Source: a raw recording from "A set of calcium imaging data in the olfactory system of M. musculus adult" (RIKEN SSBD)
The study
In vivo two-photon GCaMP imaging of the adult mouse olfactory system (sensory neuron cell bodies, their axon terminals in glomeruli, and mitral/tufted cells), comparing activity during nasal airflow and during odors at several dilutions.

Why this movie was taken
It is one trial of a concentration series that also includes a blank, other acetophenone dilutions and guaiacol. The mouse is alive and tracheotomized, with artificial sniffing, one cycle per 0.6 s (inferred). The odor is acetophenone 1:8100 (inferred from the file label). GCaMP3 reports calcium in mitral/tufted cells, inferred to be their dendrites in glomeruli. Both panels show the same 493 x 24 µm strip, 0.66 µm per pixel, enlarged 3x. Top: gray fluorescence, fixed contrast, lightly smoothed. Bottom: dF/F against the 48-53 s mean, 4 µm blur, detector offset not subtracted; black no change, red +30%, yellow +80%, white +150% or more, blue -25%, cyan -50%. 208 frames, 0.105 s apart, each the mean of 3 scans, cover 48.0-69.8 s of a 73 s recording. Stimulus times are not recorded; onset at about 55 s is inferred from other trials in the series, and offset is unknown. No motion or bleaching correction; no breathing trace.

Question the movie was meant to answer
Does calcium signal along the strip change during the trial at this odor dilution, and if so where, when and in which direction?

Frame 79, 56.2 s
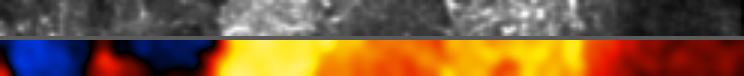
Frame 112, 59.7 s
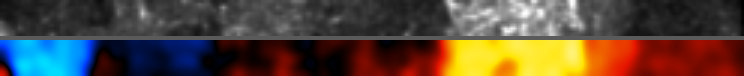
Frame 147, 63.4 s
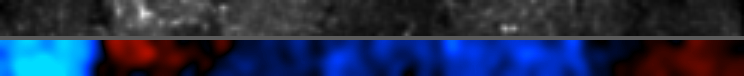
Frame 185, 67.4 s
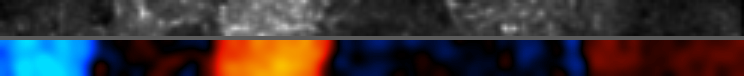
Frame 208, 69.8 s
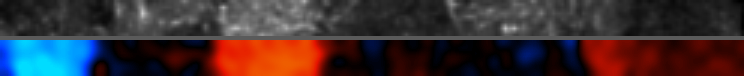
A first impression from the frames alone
Brief excitation turns into deep, arrhythmic suppression that outlasts the probable odor by 8 s. Seen: the tufts stay raised at 55.4 s, fall below baseline by 56.0-56.2 s, reach about -40% by 57.3 s and stay near -45% to 69.8 s with almost no sniff swing. Neighbors still pulse, and one becomes excited again. From my notes: this repeats at 1:900 and 1:2700, whereas the blank excites this glomerulus. Known: sensory neurons driven too hard can stop firing, and glomerular interneurons can inhibit axon terminals and tufts. Inference: this may be a very sensitive acetophenone glomerulus whose input has failed, or one under slow inhibition. The fourth glomerulus stops near 61.5 s without releasing it, so inhibition driven only by neighbors in view is unlikely.

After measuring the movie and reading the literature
Most odor-sensitive patch falls silent after brief excitation
In all three acetophenone trials opened in one mouse, one olfactory patch brightens for about a second and then loses its sniff rhythm until the movie ends, and it was already twice as bright before the odor as in a no-odor trial.

The cause of this silence was not tested: no sensory-terminal signal, lower dose, drug or trial order comes with the files. One test I could run came out against the simplest explanation. Across 28 odor-region events, size of excitation did not predict loss of sniff rhythm (Spearman -0.06); 13 of 24 excited events lost at least half of it at 63-65 s, and 0 of 4 unexcited events did.

What is seen is clear. Mitral and tufted cell dendrites in this strip pulse with each artificial sniff. When acetophenone 1:8100 arrives at about 55.2 s, the end glomerulus rises by 25% (sniff-cycle mean), falls below its usual troughs at 56.3 s and below half by 56.7 s. It stays near 31% of its starting brightness to 69.8 s, with sniff swing at the noise level and no recovery. This occurs in 3 of 3 acetophenone trials and 0 of 2 other movies, and in no other region of the strip. Stable neighbours exclude movement, focus and bleaching; frame averaging would have erased their rhythm too.

The first reader's starting level was not rest. After correcting display gain, this glomerulus was 2.0-2.2 times brighter, with 3.2-3.3 times the swing, before odor in 3 of 3 acetophenone trials compared with the single blank; the other six regions matched within about 7%. Against the blank, suppression is nearer -38% than -69%. Trace acetophenone may have been driving it, which would also explain its +67% response in the blank. Unknown trial order and valve effects are alternatives, and smaller blank rises occur elsewhere.

I favour, at about 0.5, a very sensitive channel whose sensory input fails when overdriven. Excitation comes first in 3 of 3 and grows with dose. A middle glomerulus shows a reversible form: strong excitation, fading, then renewed pulsing at over twice its baseline swing in 3 of 3, latest at the highest dose. Against it, collapse is not faster at higher dose, another glomerulus stays excited throughout, and this one is silenced after a smaller rise than its neighbours. Bulb inhibition probably operates here, since a barely excited glomerulus temporarily loses its swing, but that lifts by odor end. Slower local inhibition, or a mixture, remains open.

The nearest paper opened shows that glutamate input to these dendrites adapts and loses sniff locking at higher concentration. Related work shows reduced peripheral input after long odor, depolarization silencing in mutant receptor neurons, and a picomolar acetophenone glomerulus. What remains new is narrow: one glomerulus, one mouse, three trials, with silence lasting about 8 s beyond probable odor end and an unusually raised starting level. The source paper could not be read and may plot it.

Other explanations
1. Slow inhibition inside the bulb (presynaptic GABA-B, intraglomerular, or lateral from cells out of view), about 0.25. For: G1 falls as neighbours fire; G2 swing drops to 0.1 near 57 s at 1:8100, and guaiacol reduces G3 swing to 0.4, so inhibition probably exists here. Against: those effects lift during or at the end of odor, whereas G1 shows no lift for about 8 s after G5 stops, in 3 of 3.
2. Mixture of input fatigue and inhibition, about 0.2. Not separable here.
3. Direct receptor inhibition alone, about 0.03: G1 is excited first in 3 of 3.
4. Focus loss, bleaching or display effect, about 0.02.
For the doubled pre-odor level: trial order (blank and guaiacol may follow acetophenone trials and be left fatigued; order not recorded) or a slow change of state. For the blank excitation: solvent or valve pressure. Smaller blank rises occur in the tail (+32%, z 3.3), G6 (+16%, z 5.0) and G3 (+12%, z 5.6), so the blank is not perfectly G1-only.

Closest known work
Nearest opened: PMC8059884, Moran et al. 2021: glutamate onto mitral/tufted dendrites adapts more and is less inhalation-locked at higher concentration; suppressed M/T calcium nearly always accompanies suppressed glutamate, attributed possibly to sensory adaptation. Same: phasic-then-reduced, sniff coupling lost. Left as new: complete loss of sniff swing lasting about 8 s past the probable odor end, in a glomerulus with a raised pre-odor level.
PMC11908152 (opened), 2025 preprint: M/T glomeruli with most sensitive input decline most as dose rises; includes acetophenone; explained by inhibition. Differs: a smaller response across dose, stated not to be rapid adaptation.
PMC4585128 (opened): 30 s odor reduces later glomerular responses for up to 4 min, by reduced peripheral input.
PMC7198493 (opened): receptor neurons lacking OMP fire briefly then go silent by sustained depolarization, also to air puffs. Mutant; wild type held firing.
PMC9352350 (opened): lists a glomerulus for acetophenone/2-methylacetophenone at about 10 pM; makes trace-odor driving plausible.
PMC13116878 (opened): resting glomerular activity set partly by airflow and slightly by ambient odor.
PMC5890244 (opened): sister cells of one glomerulus, acetophenone among the ligands; no matching silence in passages read.
Lecoq et al. 2009 (PMC6666444; not open): by title, peripheral adaptation codes high odor concentration in glomeruli; possibly closer, known only by title and citation.

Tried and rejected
Motion or focus loss, bleaching, duplicate frames, saturation, spill from neighbours, and global brightness differences between movies: none explains the finding.
Averaging and excerpting: each frame averages 3 scans (0.105 s), leaving about 6 frames per 0.6 s sniff, and the other regions keep their swing in the same frames, so averaging cannot erase G1's rhythm. Blur and offset change the size, not the sign. The excerpt ends at 69.8 s, so total duration is unknown. Each movie has its own display gain (0.60-0.77 of the blank); the doubled pre-odor G1 rests on scaling by other regions and held when each region was left out in turn.
Rejected claims of mine: that any excited glomerulus loses its swing after odor (only 13 of 24 do), and that higher dose speeds the collapse.

